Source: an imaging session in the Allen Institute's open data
# Slow swings of inhibitory activity in the visual cortex of a restless beginner

This mouse was supposed to watch pictures and lick when they changed. For most of the hour it did not. It alternated between sitting still and rocking its wheel back and forth, and most inhibitory neurons of its primary visual cortex followed that alternation more closely than anything on the screen. After each restless bout they took from a couple of seconds to half a minute to settle, different cells at different speeds. The mouse usually took longer still to start answering changes.

A second process ran alongside the first. One of the eight pictures drove dozens of inhibitory cells so steadily that their calcium signal climbed from repeat to repeat, reaching the level of a restless bout within seven seconds. The shallow ones fired mostly in the grey gaps between flashes, the deeper ones throughout.

## The circuit and the experiment

Cortical inhibition comes from several families of cells. Other work has shown that parvalbumin (PV) cells restrain the cell bodies of excitatory neurons, while somatostatin (SST) cells restrain their dendrites. VIP cells, named for vasoactive intestinal peptide, mainly inhibit SST cells and are inhibited by them in return. Layer 1, just beneath the surface, holds further types, including neurogliaform cells, which spread slow inhibition widely. Together these families weigh input from the eyes against signals about the animal's own state.

Here all the families carried the calcium indicator jGCaMP8s, so they were seen together but could not be told apart. Every family name attached to a result below is a guess. Eight planes, from 36 to 284 µm deep, covered roughly layers 1 to 3 and were imaged about 9.5 times a second. They gave 473 cells, after removing duplicates between planes and doubtful outlines; silent cells are easily missed. Activity is given as ΔF/F, the fractional rise in fluorescence above a cell's baseline.

The mouse, a female of four and a half months, was at an early stage of training with natural pictures. A picture flashed for 250 ms every 750 ms, typically a dozen times, and then another took its place. A prompt lick at the change earned water. The mouse answered only 35 of 305 scored changes, or 11%. It did have some grasp of the rule: in periods when it had recently licked, it responded to 27% of changes and 4% of repeats.

## Fidgeting raises four inhibitory cells in five

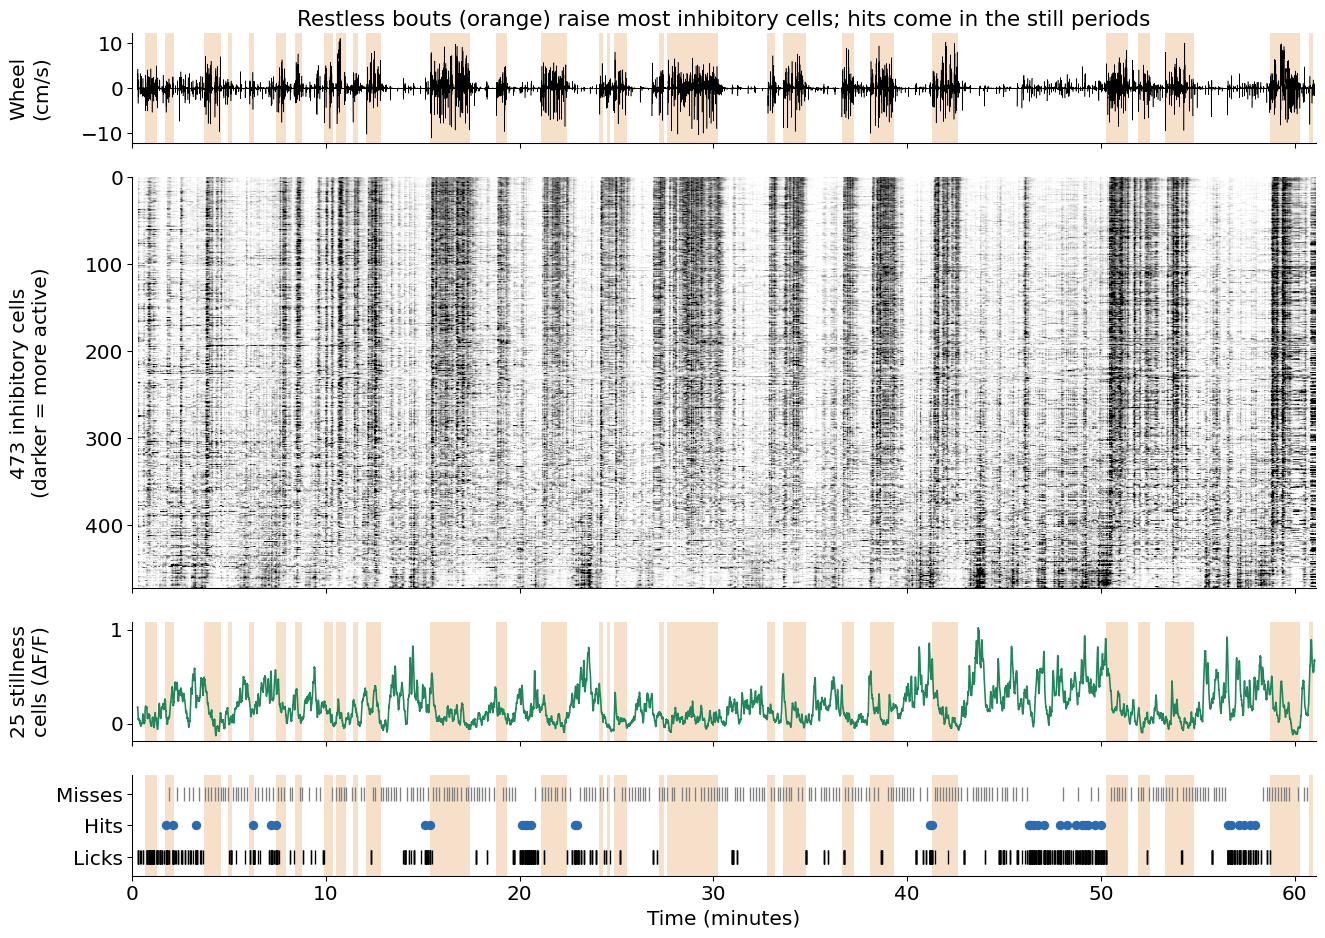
The mouse almost never ran, advancing about 5.5 m in the hour. Its activity came as 28 bouts of rocking, with a median length of 39 s, which filled 38% of the task. Wheel speed in these bouts averaged only 0.9 cm/s.

That small movement went with a large change in the cortex. During bouts, 378 cells (80%) became more active and 25 (5%) less so. Mean activity rose from 0.16 to 0.41 ΔF/F, about three times the rise caused by a new picture. On held-out stretches of the recording, wheel movement predicted 27% of the variance of the median cell, and the pictures predicted 5%. The wheel was the better predictor for 79% of cells.

Vision gained ground with depth. The pictures explained a median 2% of variance above 100 µm, 4% between 100 and 200 µm, and 9% below that. The wheel's share stayed at 26–29% throughout.

The surrounding mesh of axons and dendrites, the neuropil, brightened too, but 313 cells still rose when its signal was subtracted in full. Shaking of the tissue is also an unlikely cause. In motionless pauses within bouts, the cells remained twice as active as in motionless moments outside them. Each cell's preference was stable between the two halves of the session (correlation 0.94).

Running is known to raise the activity of PV, SST and VIP cells during visual stimulation (Pakan et al., 2016), and it comes with sustained activity in the axons that release acetylcholine (Reimer et al., 2016). This session shows broad recruitment with almost no locomotion. The probable driver is the arousal that accompanies fidgeting, although no pupil measurement was available to confirm it.

## The circuit settles at three speeds

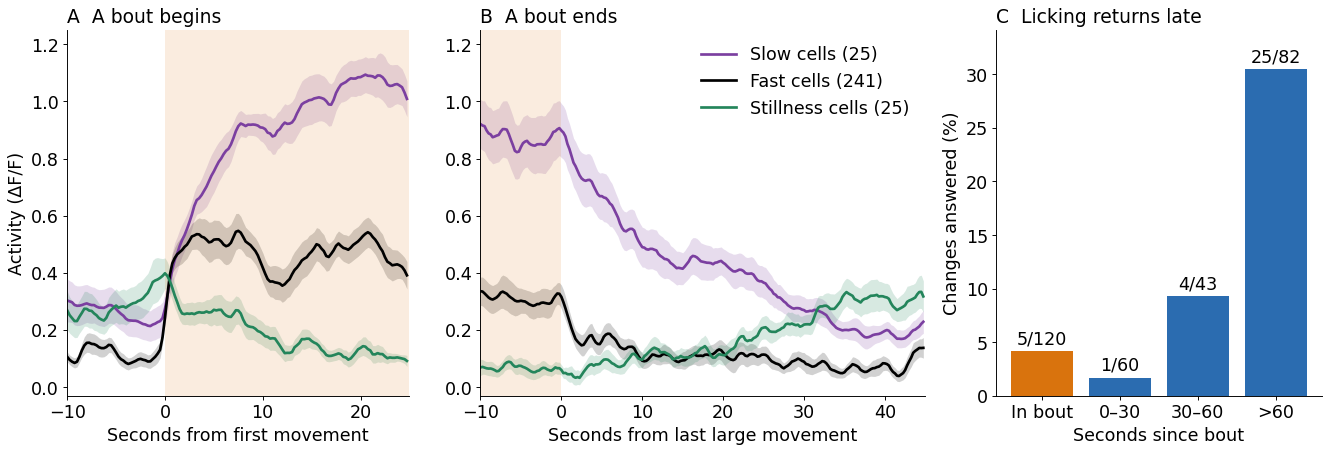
When a bout ended, the cells did not return to rest together (panel B; shading is the standard error). Of 316 cells that tracked the wheel well, 241 reflected only the last two seconds of movement or less. Across 15 bout endings followed by long stillness, these fast cells fell halfway back in about 1.5 s.

At the other end of a continuum were 25 slow cells, all between 80 and 230 µm deep. They kept climbing for some 20 s into a bout, and afterwards needed 9.5 s to fall halfway (95% interval 7–12 s). Cells picked as slow in one half of the session were slow in the other half too. The neuropil around them fell halfway in 1 s. They also treated pictures differently: flashes suppressed 44% of them, against 9% of fast cells.

Slow cells were brighter than fast ones, and abundant indicator can prolong a calcium signal. But the same cells could at times lose nearly half their signal in 2 s, so sluggish indicator is probably only part of the explanation. A lingering neuromodulatory drive may be the rest.

Slowest of all were the 25 cells that preferred stillness. Twenty-two lay above 200 µm, a range that held 64% of all cells. These stillness cells did not switch on when movement stopped. They averaged 0.07 ΔF/F in the first ten seconds and 0.29 after 30–45 s, reaching halfway at about 25 s (interval 11–31 s). They rose after 14 of the 15 endings, including all five with no licking, while their neuropil barely changed. Nor did movement switch them off at once: they faded over the first 10–20 s of a bout (panel A), although the size of that fall depends on how much neuropil is subtracted.

Stillness cells thus reflect how long the mouse has been calm. Even within still periods, their activity ran opposite to that of the slow cells (correlation −0.44). One guess is that slow cells inhibit them; another is that one lingering modulator excites the first group and suppresses the second. Gene-expression work has found interneurons that prefer quiet states, among them PV basket cells, a subtype of putative neurogliaform cells and putative layer 1 VIP cells (Bugeon et al., 2022). The last two would best suit this shallow group.

## The mouse answers mostly after long stillness

Restlessness and task performance were nearly exclusive. When the wheel had been moving substantially in the preceding five seconds, the mouse answered 1 of 92 changes. Otherwise it answered 34 of 213. The five in-bout answers in panel C above mostly preceded the movement.

Stopping was not enough. The mouse answered 1 of 60 changes in the first 30 s after a bout, 4 of 43 in the next 30 s, and 25 of 82 after more than a minute. Hits came in clusters, and the two longest still spells supplied 19 of the 35. Licking thus returned well after most cells had settled. A quiet circuit did not guarantee an answer either: mean activity was 0.13 ΔF/F before hits and still misses alike.

The stillness cells, in contrast, tended to be active when the mouse worked. When their activity just before a change was in its lowest third, the mouse answered 2 of 102 times. In the highest third it answered 21 of 102. It is tempting to call them engagement cells, but elapsed time predicted at least as well. Within still periods, their activity ranked a hit above a miss 69% of the time, against 83% for time since the last bout, an uncertain gap with such clustered hits. Beyond the first 30 s of stillness, the cells managed only 58%.

Trained mice perform best at intermediate arousal and disengage at either extreme (Hulsey et al., 2024). The bouts may have put this beginner on the over-aroused side, although it missed most changes when calm too. The stillness cells and the willingness to lick may both follow the same slow recovery, without one causing the other.

## Missed changes still reach the cortex

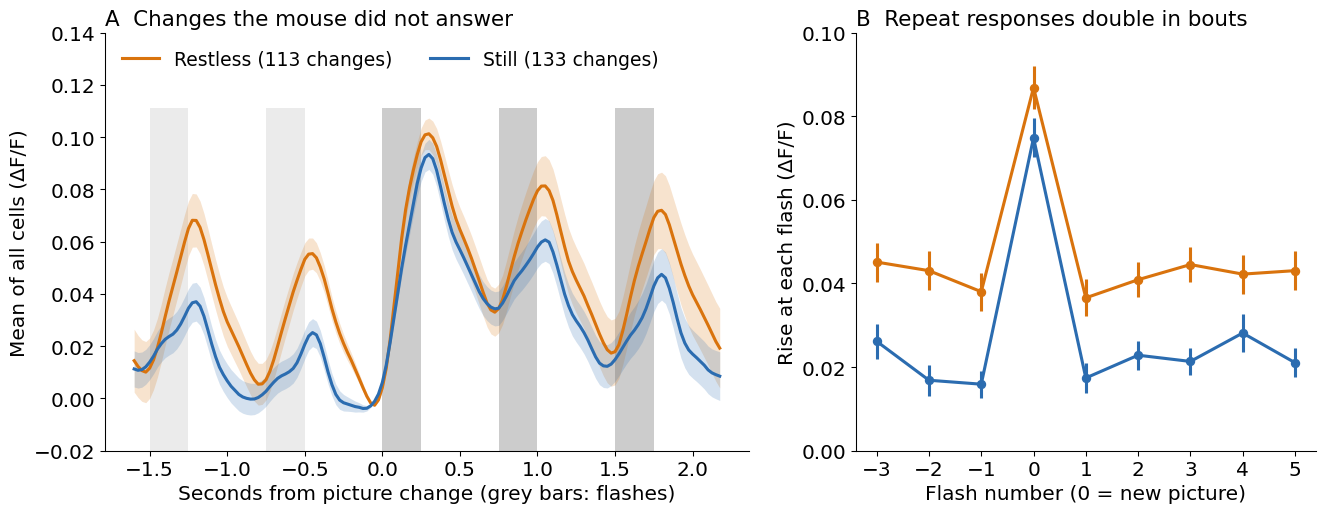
The mouse did not miss changes for lack of a visual signal. Repeated flashes excited 350 cells and suppressed 44 (about 240 and 120 with the neuropil subtracted in full), and the flash responses of 401 cells depended on the picture. On changes that drew no lick, 297 cells (63%) responded more to the new picture than to the preceding repeat, and none responded reliably less.

The population's response to the first flash identified the new picture on 94% of hits, 95% of still misses and 96% of restless misses, in held-out trials where chance was one in eight. Over the first quarter second, responses on hits were only slightly larger than on still misses (0.076 against 0.065 ΔF/F). They pulled clearly ahead in the next quarter second (0.14 against 0.09), as the mouse moved and began to lick.

Restlessness strengthened visual responses, but unevenly. It doubled the response to a repeated picture, from 0.021 to 0.041 ΔF/F, while the response to a new picture went only from 0.075 to 0.087. A change therefore evoked 3.6 times the repeat response in stillness and 2.1 times in a bout. One might blame the restless misses on this loss of contrast. However, the population distinguished changes from repeats with 84% accuracy in both states. Across all flashes it identified pictures better during bouts, 82% against 72%. The failure probably lies downstream, in whether the mouse acts on the signal.

For the average response, the previous stimulus mattered mainly through whether it was the same picture. A single flash was enough to bring the next response down to the repeat level (panel B). Neither the length of the preceding run, nearly always ten flashes or more, nor the similarity of the two pictures' activity patterns detectably affected the change response. There was a weak hint of longer memory: pictures last seen within 15 s evoked about 20% less than average. Rapid, picture-specific adaptation in the excitatory inputs to these cells would account for most of this pattern.

## One picture builds up inhibitory activity

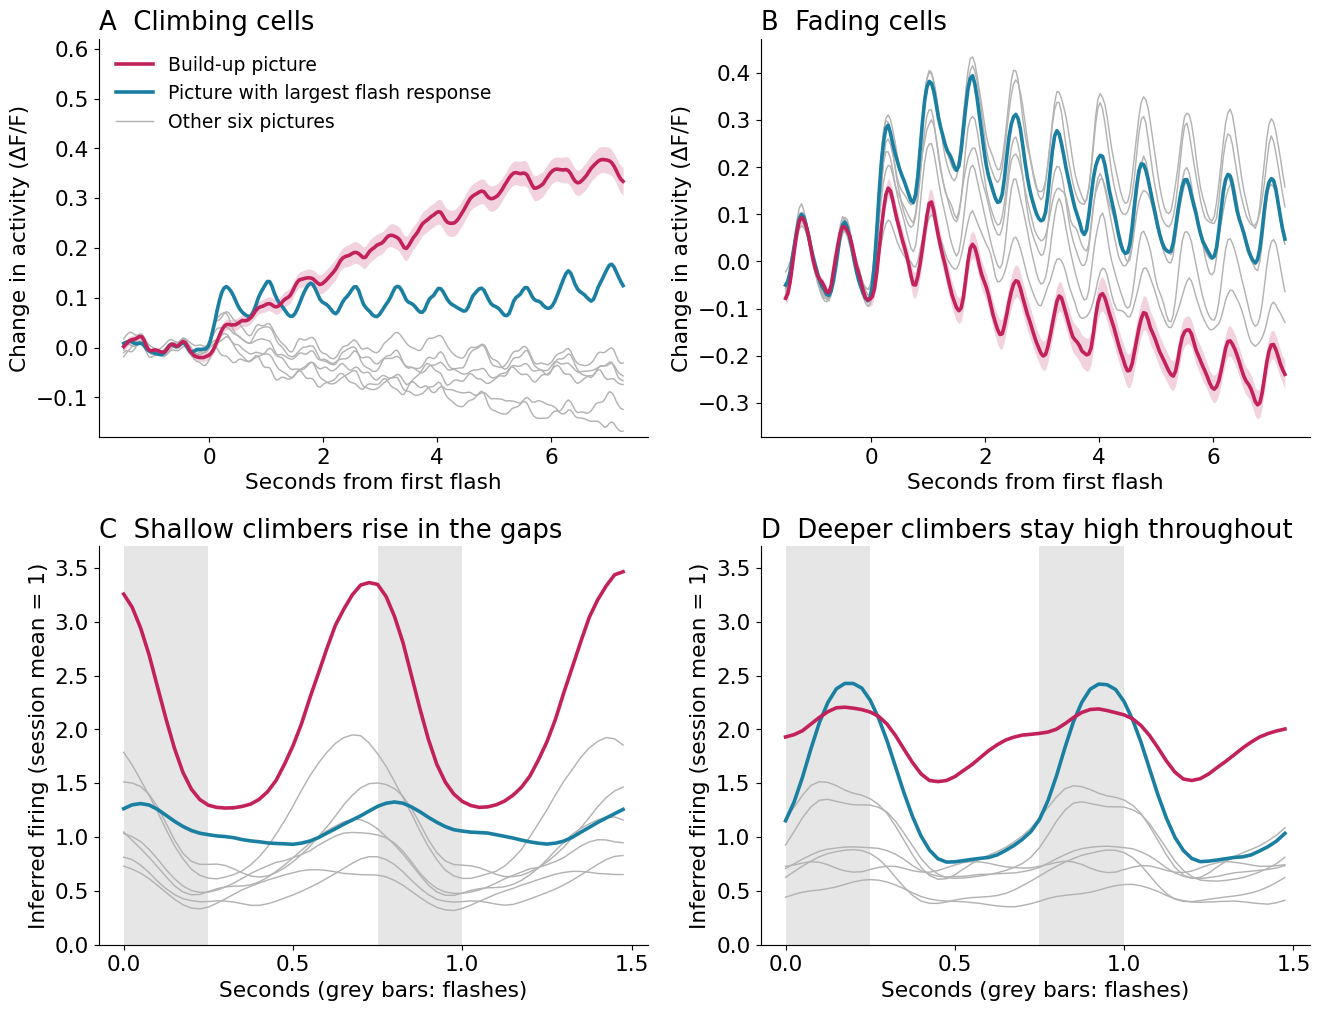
One picture reversed the usual effect of repetition. By a strict criterion, the calcium signal of 64 cells (14%) kept climbing between its early and late repeats. Six of the other pictures did this to no cell, and the seventh to two, which is no more than shuffled picture labels could produce. Another picture gave larger flash responses, but this one held the whole population at its highest sustained level.

The 64 cells rose from 0.21 ΔF/F before the picture appeared to 0.59 by its ninth flash (panel A). Restless bouts took the same cells to 0.54. They were scattered across the field of view, and all but one lay at 80 µm or deeper.

The climb was dependable. Cells chosen from one half of the session climbed, as a group, in the other half on 40 of the picture's 41 runs. The 64 cells climbed on all 16 runs in which the wheel stayed essentially motionless, and the picture did not provoke extra movement. Their raw fluorescence rose by 11% between early and late repeats, while nearby neuropil rose by 2%.

Much of the smooth climb is calcium accumulating. Firing inferred from the calcium signal jumped to 2.3 times its earlier, rather quiet, level within the first two flashes, then grew more modestly, to 3.1 times by flashes seven to nine. The drive ended with the picture: fluorescence took several seconds to drain away, but inferred firing was back near its usual level by the second flash of the next one.

The climbers kept two rhythms. In the shallow third, at 118 µm or above, inferred firing rose through the grey gap, peaked just as the next flash was due, and then fell (panel C). These cells kept much the same timing under the other pictures, at about half the height or less. The deeper two-thirds stayed high through flash and gap alike, with only a mild dip (panel D). Under the picture with the largest flash responses they instead fired in pulses, peaking about 0.2 s after onset.

Other work suggests who the shallow cells are. VIP cells in this task ramp up between flashes of familiar pictures and are suppressed at picture onset, but are driven by novel pictures (Garrett et al., 2020). Under prolonged stimulation, VIP and PV cells tend to grow more responsive over seconds while most SST cells fade (Heintz et al., 2022). Here 12 strongly flash-driven cells, all at 162 µm or deeper, sank from 0.27 to 0.05 ΔF/F as the 64 rose (panel B). Fading was common under other pictures too, so this is weak evidence of a link.

My guess is that this picture poorly drives the local SST cells, letting VIP-like cells escape in each gap and releasing the deeper climbers as well. The picture itself was not available for inspection, and a slow change in pupil size or gaze specific to it cannot be excluded. The height of the ramp between flashes depended strongly on the picture, although all eight shared the same timing and reward rule. It could be a delayed response to the picture's disappearance as easily as anticipation of the next flash.

## Free water can stir the circuit

After long runs of misses, the apparatus gave a free half-size drop with a picture change. Ten of 22 such drops drew no lick within five seconds. The twelve given while the mouse was still raised mean activity by 0.22 ΔF/F over the next three seconds. Earned rewards raised it by 0.13 and ordinary missed changes by 0.04.

The free drops also brought a jerk of the wheel, so this is probably the movement and arousal response again, set off by the valve or the water. The mouse licked after eight of the twelve and usually stayed calm. The other four were each followed at once by a restless bout, with the slow cells rising by 0.38–0.84 ΔF/F. Only about 5% of ordinary still misses led so promptly to a bout, although over the following half minute bouts were not reliably more common after drops. With such small numbers, it remains a suggestion that a drop meant to draw this beginner back sometimes tipped it into the state in which it did not work.

## Almost no recorded cell is blind, and a few largely ignore the body

Seventeen cells showed no flash response, no picture preference in that response, and no change response. They were far from silent, since 16 of them followed the alternation between restlessness and stillness. Most were not blind either. In 15 of the 17, activity drifted over several seconds to a level that depended on the picture. Only two cells out of 473 showed no visual influence by any of these measures. Brief responses to flashes therefore understate how widely vision reaches the inhibitory population.

In about 15 cells the usual balance was sharply reversed: pictures explained over 20% of their variance and movement under 5%. All lay at 162 µm or deeper. One, at 162 µm, was the most visual cell recorded, with pictures explaining 64%. Four pictures held it at 0.7–1.1 ΔF/F and the other four at 0.2 or less, although bouts still raised its mean from 0.5 to 0.7. A second, at 192 µm, was the most reliable climber, going from 0.29 to 1.26 under the build-up picture. A third, at 284 µm, barely registered individual flashes, yet slid between two levels: 0.31–0.38 under four pictures and 0.11 or less under the rest.

Such cells signal which scene is being repeated, with little regard to the animal's state, though slow calcium helps carry that signal through the gaps. They may pool a selective set of excitatory neighbours and receive less of the arousal input that dominates the cells around them.

## What this session adds

These are correlations from one hour in one mouse, without excitatory cells or cell-type labels, so they do not show how much inhibition the excitatory neurons actually received. They do show that the inhibitory population meets each flash in a condition set by the preceding seconds to tens of seconds. That condition depends on how recently the mouse fidgeted and on which picture has been repeating. The identity of a new picture came through in every state, while the mouse's readiness to act on it came and went.

